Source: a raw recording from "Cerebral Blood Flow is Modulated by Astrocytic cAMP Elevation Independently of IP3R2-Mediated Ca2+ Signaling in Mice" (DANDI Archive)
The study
The authors express bPAC, a bacterial enzyme that makes cAMP under blue light, in mouse cortical astrocytes by AAV. They ask whether a rise in astrocyte cAMP changes vessel diameter, and whether this needs calcium release through IP3R2.

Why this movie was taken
It is one of several recordings, in different mice and with pulses of 200 ms, 1 s or 3 s, that follow astrocyte calcium around bPAC activation. Here: male C57BL/6j mouse, about 10 weeks, ketamine-xylazine anaesthesia, one 1 s pulse at 14.2-15.2 s. Somatosensory cortex is seen from above with a one-photon macroscope. Left: fluorescence of a red astrocytic calcium indicator (brighter when calcium rises); vessels are dark, single cells are not resolved. Right: smoothed brightness change from the first 14 s (mid-grey none, black -26.9%, white +26.9%). The even flash during the pulse is light leaking into the camera. The clip is an excerpt, 0-89.4 s, 150 frames 0.6 s apart, each averaging 3 raw frames. Motion and bleaching are uncorrected; blood volume, movement and bleaching also alter brightness. Scale not recorded. Not selected for its content; may be uneventful.

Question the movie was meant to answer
Does the astrocyte calcium signal change after the blue-light pulse and, if so, in which direction, when, where and for how long?

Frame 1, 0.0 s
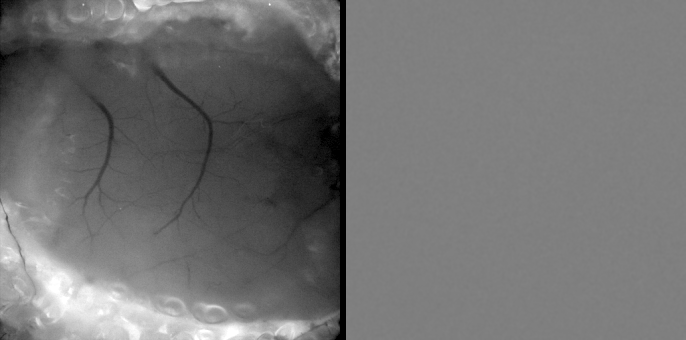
Astrocytes tile this cortex, each sending endfeet onto vessels and fine processes around synapses, so a change in their calcium can reach both blood flow and neurons. The red indicator reports their cytosolic calcium, pooled here over many cells and some depth. Pial vessels stand out as dark branching trees because haemoglobin absorbs light and blood carries no indicator; the two thick trunks are probably veins and the finer branches a mixture, though this frame cannot settle that. The glowing rim is probably bone and cement around the window, not astrocyte signal.

The astrocytes also carry bPAC, which under blue light turns ATP into cAMP. In other work, astrocytes make cAMP through Gs-coupled receptors for noradrenaline or adenosine, and calcium release from their endoplasmic reticulum runs largely through IP3R2. The pulse skips the receptors, so it asks whether cAMP alone can move calcium.

At this moment, 14 s before light, the astrocytes sit at their resting calcium: the change map is almost uniformly neutral, with no local hot spot or wave. Ketamine-xylazine probably helps keep them quiet, since anaesthesia suppresses astrocyte calcium events and xylazine reduces noradrenaline release. Brightness differences across the cortex may reflect expression or illumination, so they do not map calcium.

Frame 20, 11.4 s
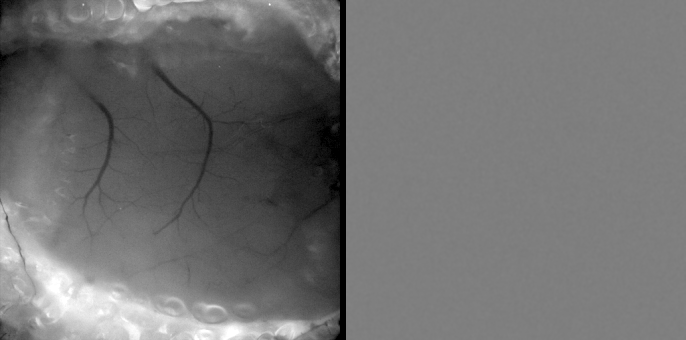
The astrocyte population holds its resting calcium through these 11 seconds: the change map stays neutral across the cortex, and no patch brightens, spreads or fades beyond the flicker between frames. The map is referenced to this same period, so its average must be near zero, but a wave or a brief surge within it would still have stood out. Single-cell or fine-process events could be happening and cancel out in the pooled signal, so this is quiet at the population level, not proof that every cell is silent.

The pial vessels also keep their course and apparent calibre, so no obvious change in blood volume is altering the signal. Resting calcium probably reflects a balance between slow leak from the endoplasmic reticulum and entry across the membrane, and removal by pumps. bPAC has not yet been driven, and the stable baseline suggests that the imaging light is not triggering a visible calcium response by itself.

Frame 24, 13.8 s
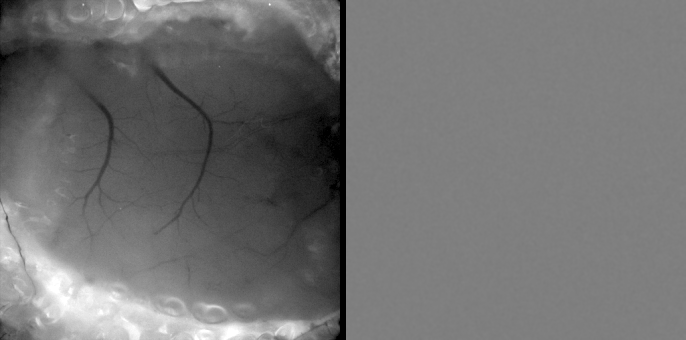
The astrocytes are still at resting calcium 0.4 s before the blue light: the change map stays neutral across the whole cortex, with only frame-to-frame flicker, and the pial vessels keep their course and apparent calibre. No spontaneous wave is therefore under way that could later be mistaken for a response to the pulse.

The cells probably enter the pulse with low cAMP, since bPAC has little activity in the dark and phosphodiesterases keep breaking cAMP down, although nothing here measures cAMP. Their endoplasmic reticulum is presumably loaded with calcium, leaving room for a rise through IP3R2; a fall would also be possible if cAMP reduced entry or sped up removal. Any lasting departure from this level once the light leak has ended would be a candidate response, still to be weighed against blood volume, movement and bleaching.

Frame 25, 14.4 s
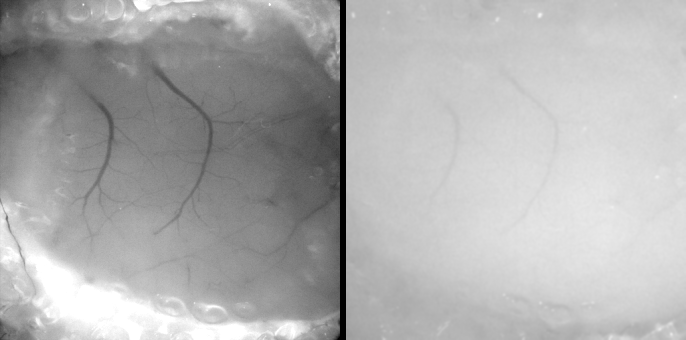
The blue light is now on, so bPAC in the astrocytes should be absorbing photons through its flavin and starting to turn ATP into cAMP. Any calcium response at this moment is masked. The change map jumps across the whole field within one frame, by about 17-21% in cortex and 10-14% in the bone and cement rim, where few astrocytes are expected; that fits light leak rather than cells releasing calcium, which would probably build more gradually and unevenly.

Even the map's structure has a non-calcium explanation. The large pial vessels gain less brightness than the cortex around them, as expected if haemoglobin absorbs the added light, and they keep their course and apparent calibre, so they show no dilation or constriction yet. The weaker relative gain at the rim probably reflects its high starting brightness.

Blue light can also briefly change the fluorescence of some red indicators without calcium, so even the first moments after the pulse will need caution.

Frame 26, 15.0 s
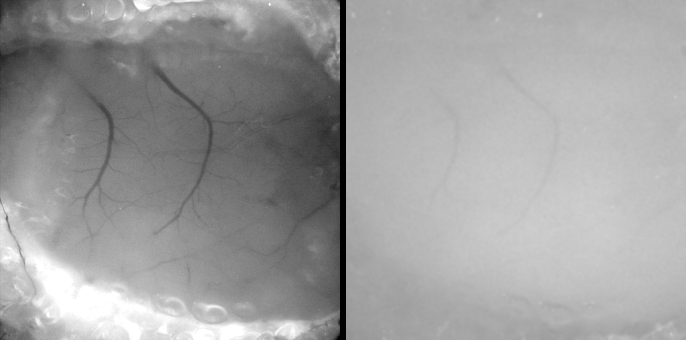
The astrocytes have now received nearly all of the 1 s pulse, so bPAC should be building up cAMP. The fall in brightness since the last frame should not be read as calcium falling. The change map drops everywhere at once, including the rim, with large vessels still as faint darker lines. That is what ending light leak would do: the pulse stops at 15.2 s, so this averaged frame probably mixes lit and unlit raw frames.

The drop is not quite even, however. Tissue around and between the two trunks keeps about 77% of its gain, cortex beyond the larger trunk 73% and the rim about 70%. A small extra signal, perhaps 1-2%, may therefore already lie under the fading flash, from early calcium release or from a blue-light effect on the indicator.

The cAMP signal need not stop with the light. In neurons carrying bPAC, a cAMP-gated current peaks about 1.2 s after a brief flash and takes about 10 s to halve (PMC8522238). Cyclic AMP in these astrocytes probably stays high for seconds in the dark, time enough for PKA or Epac to act on calcium release. The pial vessels still show no obvious calibre change.

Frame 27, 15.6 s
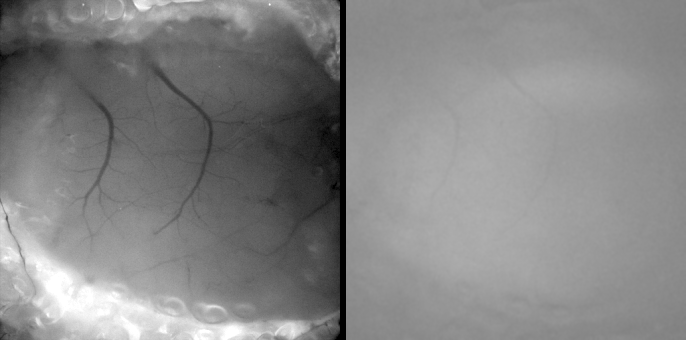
The astrocytes now give the first candidate calcium response: with the light off, their signal stays above baseline, and unevenly. Around and between the two vessel trunks about half of the gain seen during the pulse remains, roughly 9% above baseline, and a band beside the larger trunk near the window edge keeps about 7%. Cortex beyond the larger trunk has lost three quarters of its gain and sits near 5%, and the rim near 3%. This patchiness differs from the flash pattern, which was strongest beyond the larger trunk, so simple light leak no longer explains it well.

Cyclic AMP made during the pulse may already be promoting calcium release in regions with more bPAC, though that would be fast. Blue-light photoactivation of the red indicator could also leave an uneven residue; in R-GECO1 such a residue fades with a half-life under 1 s (PMC3586699). Fading over the next seconds would favour that; growth or spread would favour calcium. The pial vessels keep their calibre, so a large blood-volume change looks unlikely.

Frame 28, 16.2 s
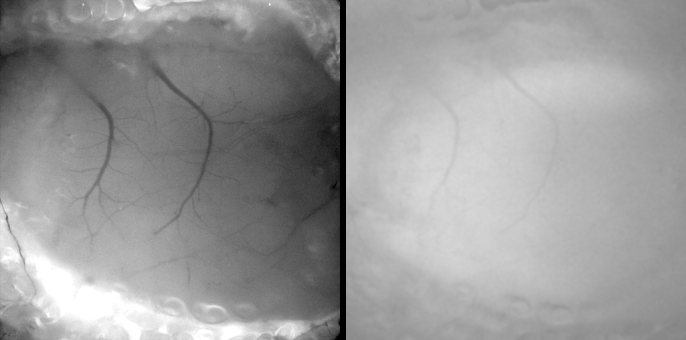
The astrocytes' calcium is now probably rising. In the dark, about 1 s after the pulse, their signal roughly doubles its gain over baseline, to 16-17% around and between the trunks, 14% in the band near the window edge and 10% in cortex beyond the larger trunk. Neither light leak nor a fading photoactivation residue should grow like this, so calcium becomes the better explanation for much of the uneven signal at 15.6 s.

The rise strengthens the earlier pattern. It climbs everywhere within the same frame with no sharp travelling front, as expected if each astrocyte responds to its own cAMP. PKA potentiates IP3R2, but cAMP does not open IP3 receptors without IP3 (PMC5471599), so the cells would also need some resting IP3 or a route such as Epac that makes it. The rim brightens too, to 7-8%, nearly as much as the far cortex; light from responding cells probably reaches it by scattering, so it is not an astrocyte-free control.

The large vessels stand out as weaker gain, presumably because blood carries no indicator. They show no clear calibre change, so blood loss is an unlikely cause.

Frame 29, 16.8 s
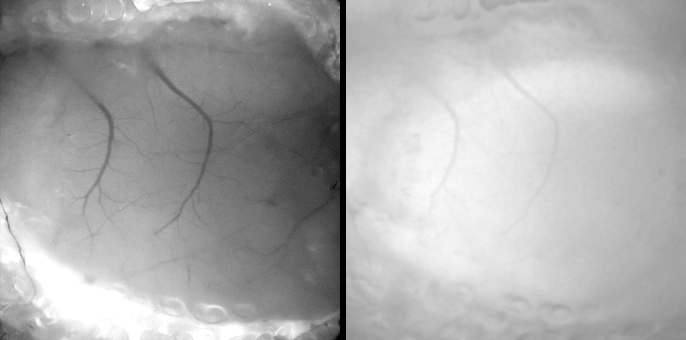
The astrocytes' calcium is still climbing fast. About 1.6 s after the pulse, their signal reaches about 24% above baseline around the smaller trunk, 22% between the trunks and 14% in cortex beyond the larger trunk. The step from the last frame is a little smaller than the one before where the response is strongest, about 7% against 9%, and almost unchanged beyond the larger trunk, about 4%. The release or entry of calcium therefore still outpaces the pumps. Cyclic AMP is probably still high, and calcium's own positive feedback on IP3R2 could help sustain the rise, though this recording cannot show which store or channel supplies it.

The regional order holds: tissue around the smaller trunk leads, and cortex beyond the larger trunk also rises strongly, without a front travelling into it. That still suits cells responding in parallel, probably with differences in bPAC, indicator or light. The leading tissue is nearing the map's upper limit, so its peak may be clipped.

Finer vessel branches now show as weaker gain against the brighter tissue, with no clear calibre change.

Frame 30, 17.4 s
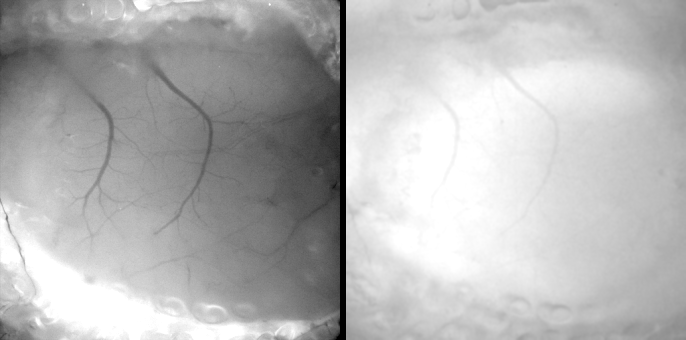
The astrocytes' calcium is still rising 2.2 s after the pulse, but clearly more slowly. Cortex beyond the larger trunk gains about 2% in this step against 4% in the one before, and tissue between the trunks and near the window edge gains about 2.5-3% against 6%. Their signals now stand near 16%, 25% and 23%. Only the tissue around the smaller trunk is widely at the map's limit of about 27%; the fluorescence view, not clipped there, puts it only slightly above that and slowing in the same way.

Slowing everywhere at once would fit pumps catching up as calcium rises, or high calcium starting to close IP3R2 and stores running down; an indicator nearing saturation would look similar, but it is less likely to brake weak and strong regions together. Because static background light dilutes the pooled signal, the indicator's own change is probably larger than these percentages.

The finer vessels fade from the map mainly because the tissue around them is at or near its limit; the fluorescence view shows the same branches, with no clear calibre change.

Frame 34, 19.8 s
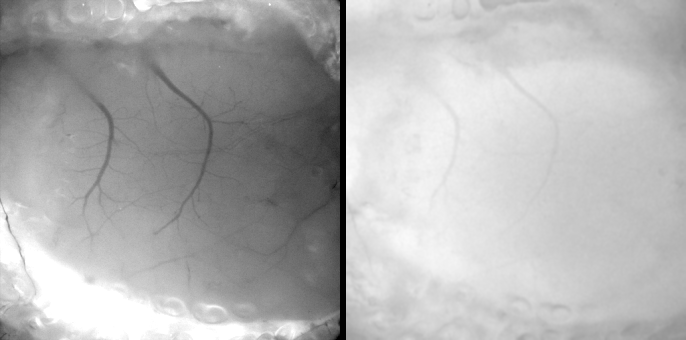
The astrocytes' calcium has passed its peak and begun to fall. Most of the cortex peaked around 18.0 s, about 2.8 s after the pulse, at roughly 28% above baseline around the smaller trunk, 25% between the trunks and 17% beyond the larger trunk; the rim and the outermost cortex peaked about 0.6 s later. All have since declined, more slowly than they rose, to about 22%, 19% and 14-15%. The regional order is unchanged, with no receding front.

Removal by pumps now probably exceeds release and entry. Because cAMP probably outlasts the light by seconds, the fall suggests that calcium release is limiting itself, through IP3R2 closure or store depletion, rather than that cAMP has gone.

Increased blood volume could also dim the signal. A fine vessel crossing between the trunks keeps its full contrast in the map while the trunks' contrast weakens, possibly an early arteriole dilation, but no calibre change is clear yet.

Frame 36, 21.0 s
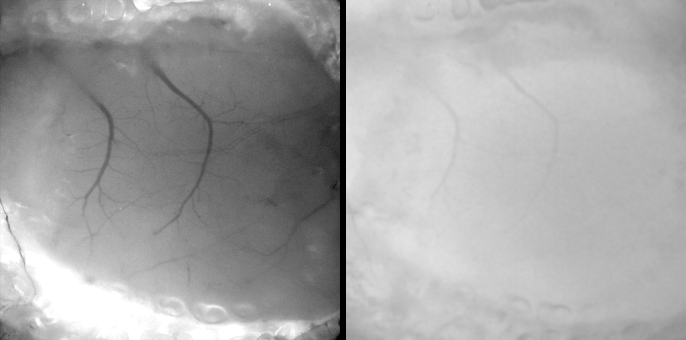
The astrocytes keep bringing their calcium down at a fairly steady pace, roughly 2.6% of baseline brightness per 0.6 s around the smaller trunk and 1.5% beyond the larger one, about a third of the steepest rise in each place. About 5.8 s after the pulse, their signal is still about 11% above baseline beyond the larger trunk and 17% around the smaller one. All regions fall together and keep their order, so the response ends as it began: many cells in parallel, with no visible wave retreating across the cortex.

SERCA and plasma-membrane pumps probably now outpace a shrinking release. If cAMP is still raised, calcium is adapting to the cAMP signal rather than tracking it. The indicator's own unbinding may slow the apparent decline.

The fine vessel crossing between the trunks is as dark in the map as at 16.8 s, although the tissue around it has lost a third of its signal and the trunks and other fine branches have faded in step with it. A little extra blood in that vessel, as in a slight arteriole dilation, would explain this, but its calibre cannot be measured here. A diffuse increase in blood volume could also contribute to the dimming.

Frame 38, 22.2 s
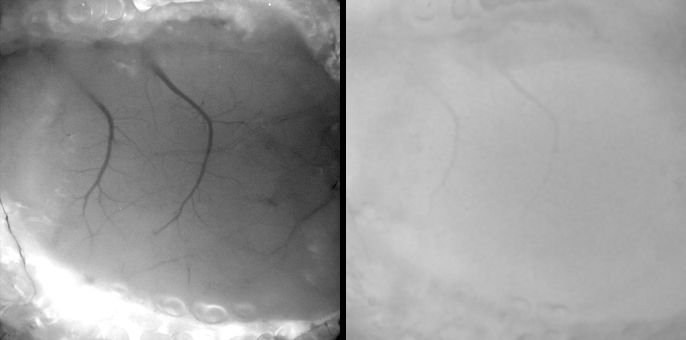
The astrocytes are still lowering their calcium, and a little more slowly. About 7 s after the pulse, their signal is roughly 8-9% above baseline beyond the larger trunk and 13% around the smaller one, falling by about 1.5-2% of baseline per 0.6 s. About half of the peak remains in both places.

The stronger responders lose more in absolute terms, so the gap between regions narrows while the order holds. Each part of the cortex sheds a roughly similar share of its remaining signal, as expected if pumps clear calcium in proportion to how much is left. The match is not exact: the central cortex is already below half of its peak, while the window margin and rim lag by about a second. Regional differences would then lie mainly in how strongly the cells responded, or in expression and light, with clearance only slightly slower toward the edge.

The trunks fade in the map as the tissue around them dims, without clear calibre change. Whether calcium will settle at baseline or undershoot it remains open.

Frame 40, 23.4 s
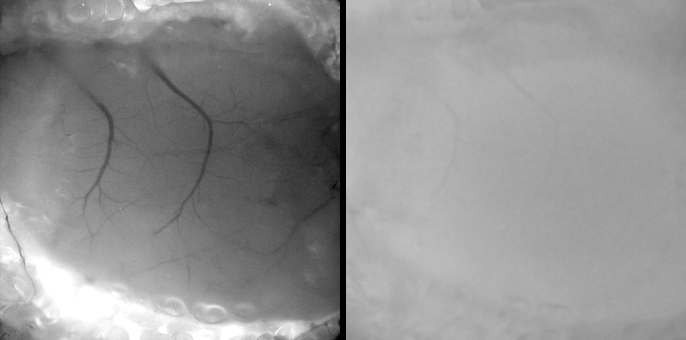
The astrocytes keep clearing calcium. About 8 s after the pulse, their signal is near 6-7% above baseline beyond the larger trunk and about 10% around the smaller one, so roughly 1-1.5% of baseline is lost per 0.6 s, a little less than before. Since 19.8 s the decline roughly fits a single exponential heading for the old baseline, with a time constant of about 4-5 s. That supports clearance in proportion to what remains, with little sign so far of a sustained release holding calcium at a plateau.

If cAMP is still raised, as its slow decay in other cells suggests, the stores are probably depleted or IP3R2 desensitised, so lingering cAMP no longer draws out much calcium. The regions still fall in parallel, and the trunks fade further from the map without visible calibre change. Slow blood-volume dimming could speed the apparent fall, and this recording cannot separate it from clearance.

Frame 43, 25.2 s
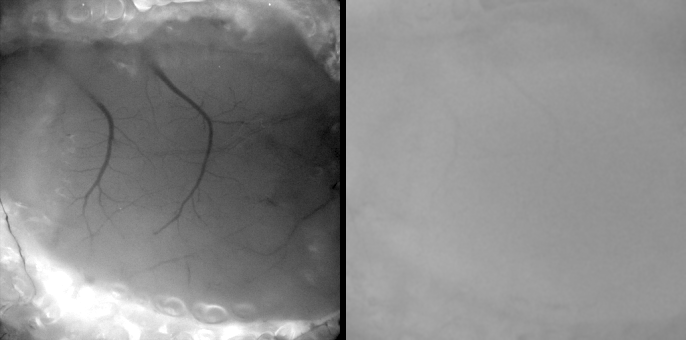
The astrocytes are still clearing calcium, and the whole population is approaching its resting level. Ten seconds after the pulse, their signal is roughly 4-5% above baseline beyond the larger trunk and about 7% around the smaller one, after losing about 1% of baseline or slightly less per 0.6 s. The earlier exponential predicted about 5% beyond the larger trunk, so clearance in proportion to what remains still fits; no late plateau or second rise appears. The same regional order persists, now as a shallow gradient.

The large trunks have almost vanished from the map as the tissue around them dims, so their contrast came mainly from the calcium signal. A fine vessel crossing between them is still faintly darker. That would suit a slight arteriole dilation, but it is close to noise and no vessel visibly changes calibre. Whether pumps stop at the old baseline or blood volume or bleaching carries the signal below it is still open.

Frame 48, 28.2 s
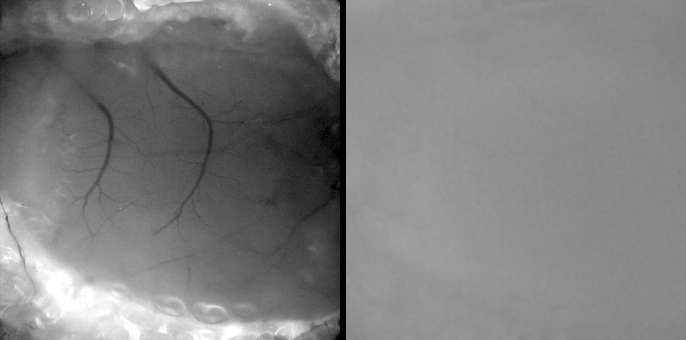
The astrocytes have nearly completed their return toward resting calcium, and the fall is tapering off. Thirteen seconds after the pulse, their signal is only about 2% above baseline beyond the larger trunk and 4-5% around the smaller one, losing roughly 0.5% of baseline per 0.6 s, about half the earlier pace. This is close to what the earlier exponential predicted, though slightly above it around the smaller trunk, so pumps clearing calcium in proportion to what remains still explain most of the decay, and the regions keep their shallow order.

No second rise appears although cAMP may have stayed raised through much of this period. The stores are therefore probably still depleted or IP3R2 still desensitised, or cAMP has by now fallen too; the recording cannot tell these apart.

The fine vessel crossing between the trunks is now hard to see in a single frame, but averaged over 24-29 s it is the clearest fine vessel left in the map, while the other fine branches have faded with the tissue. That fits slightly more blood in this one vessel, perhaps a small arteriole dilation, though no vessel visibly changes calibre. The signal has not yet gone below baseline.

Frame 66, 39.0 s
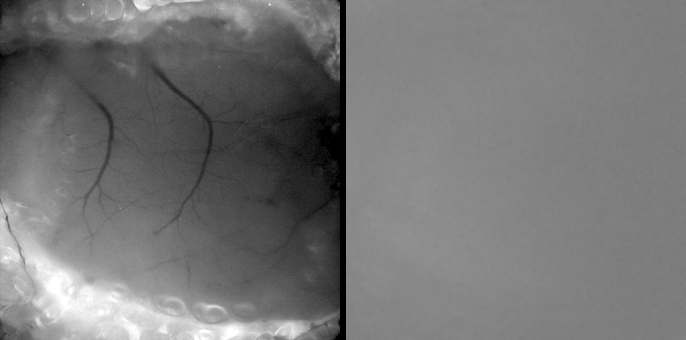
The astrocytes have brought their calcium essentially back to rest. Cortex beyond the larger trunk reaches baseline within about 1% by 36-39 s, and tissue around the smaller trunk is still about 2% above it. Most of the remaining fall comes before about 35 s, and the signal then flattens without a second rise or clear undershoot.

The earlier exponential would leave under 1% around the smaller trunk, so a small slow component persists there. Across the cortex this remainder follows the map of the peak response closely, as a slow tail of the same response would: residual cAMP-driven release, or slow clearance. Lingering change in the indicator itself would share that pattern, and drift or blood volume could add to it. The rim shares the gradient, but it also brightened during the response, so that does not count against calcium.

The extra darkness of the fine vessel crossing between the trunks has gone by about 33-39 s. If it was a small arteriole dilation, it lasted little longer than the calcium rise. The large trunks and the fine branches toward the far cortex absorb as they did before the pulse.

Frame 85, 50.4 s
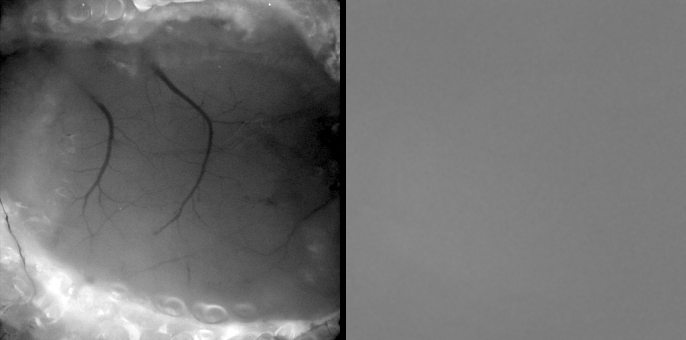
The astrocytes stay close to resting calcium from 24 to 35 s after the pulse. No second rise, wave or local event appears, so any lingering cAMP is not driving renewed population-wide release. The slow decline is uneven: tissue around the smaller trunk loses about 1.5% and ends within 1% of baseline, while cortex beyond the larger trunk loses only about 0.5% and lies slightly under it. Beyond the larger trunk this is close to the drift already present before the pulse. Around the smaller trunk it is about three times faster than that drift, so bleaching at the earlier pace does not fully account for it there.

Pumps could be clearing a last slow remnant of calcium in the strongest responders, or blood volume could be rising slowly. The top rim falls as much, but it carried much of the response too, so it cannot decide between them. This is not good evidence for a calcium undershoot.

The large trunks and the fine vessels toward the far cortex keep the same depth and width, so no late arteriole narrowing is seen.

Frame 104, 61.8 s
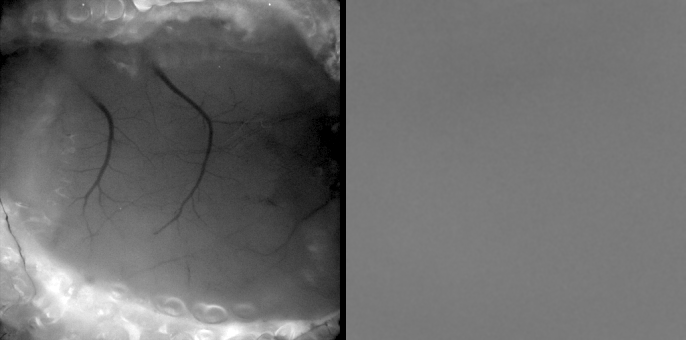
The astrocytes show no new calcium response from 35 to 47 s after the pulse, so any cAMP still present is not driving visible population-wide release. The signal now lies about 1% below baseline over most of the cortex and about 2% below in the band near the window edge. Tissue around the smaller trunk has lost another 1.7% and cortex beyond the larger trunk only about 0.5%, so the two now match. The last trace of extra signal in the strongest responders has gone, and nothing here suggests a lasting calcium elevation.

The slide remains slow and smooth. Its faster part follows the tissue that responded most, which suits either the end of a slow calcium tail or faster bleaching where indicator supplies more of the light. The rim falls too, but it shared the response and so is no clean control. A small undershoot could hide within this.

The large trunks keep their calibre, and the finer branches absorb as much as they did before the pulse, so no vascular response is seen at this stage.

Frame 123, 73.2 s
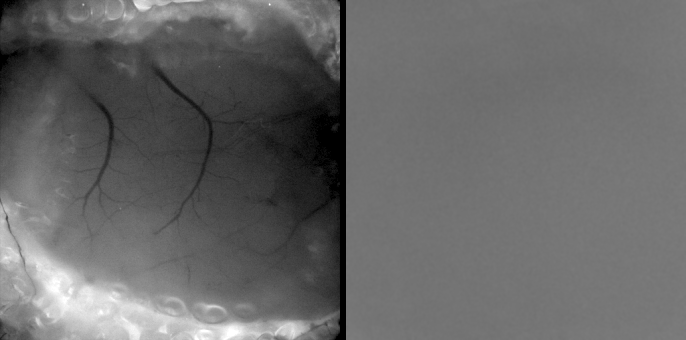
The astrocytes show no further calcium response from 48 to 58 s after the pulse: no region rises, no wave crosses the cortex, and no second release appears. In neurons, cAMP made by bPAC after a brief flash halves in about 10 s (PMC8522238), so most of the cAMP has probably gone by now, although its level is not measured.

The regional order has now reversed. Tissue around the smaller trunk slips by almost 2%, to about 3% below baseline, while cortex beyond the larger trunk loses only about 0.7%, to about 2% below; the two crossed at roughly 62-65 s. The band near the window edge is also about 3% below. The strongest responders have therefore become the lowest. Faster bleaching where indicator contributes more of the light would do this, and the drift before the pulse was steeper in the same tissue. A slow rise in blood volume or a small calcium undershoot would look similar.

The large trunks and their finer branches keep their course and apparent calibre, so nothing new supports a late vascular response.

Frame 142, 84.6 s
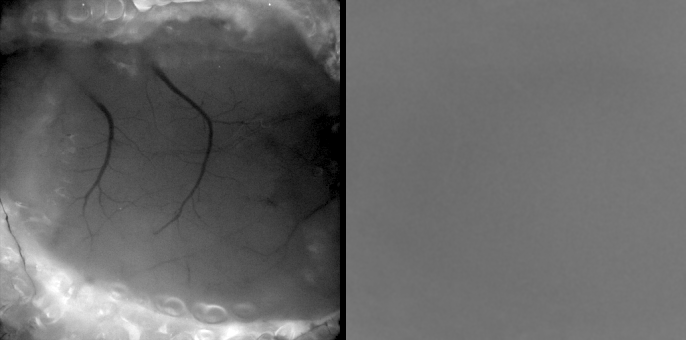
The astrocytes remain without a new calcium response 58-69 s after the pulse: no region rises and no wave crosses the cortex. The slow loss is easing. Tissue around the smaller trunk reaches about 4% below baseline and cortex beyond the larger trunk about 2%, having lost about 0.9% and 0.2% since 73 s. The gap between them is now 1.8%.

The deficit is almost a negative of the response: the more a piece of cortex brightened after the pulse, the further it now lies below baseline. A small undershoot is possible, for instance if pumps are still refilling stores. Faster bleaching where indicator contributes more of the light would give the same map. The drift before the pulse, carried on unchanged, would already leave about 3% and 2% in these two places, so bleaching could explain most of it, though that slope is uncertain over only 14 s. A little more blood could also contribute. The trunks and finer branches keep their apparent calibre.

The only clear population response therefore remains the calcium rise that peaked about 3 s after the pulse and was largely over within 15-20 s.

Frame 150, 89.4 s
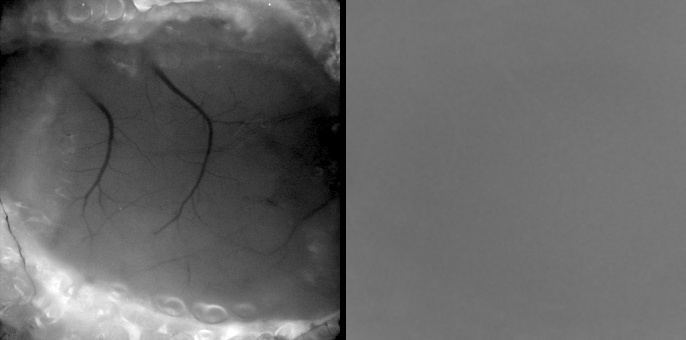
The astrocytes stay at rest to the end of the clip, 69-74 s after the pulse: no region rises and no wave or second release appears. The change map barely moves, ending about 4% below baseline around the smaller trunk and a little over 2% below beyond the larger one. This gap is too steady to be flicker and follows the strength of the earlier response, but bleaching or slightly more blood still explains it as well as a small calcium undershoot does.

Over the whole movie, one brief pulse gave one calcium rise. It was nearly synchronous across the cortex, strongest around and between the trunks, and cleared mostly as pumps would clear it, with a faint slow tail. Its growth in the dark argues against light leak or indicator photoactivation as its main cause. The link to cAMP remains an inference, because this recording includes no bPAC-free or IP3R2-deficient control. No vessel changes calibre measurably at this resolution; a single fine vessel crossing between the trunks may have held a little more blood from about 20 to 30 s.

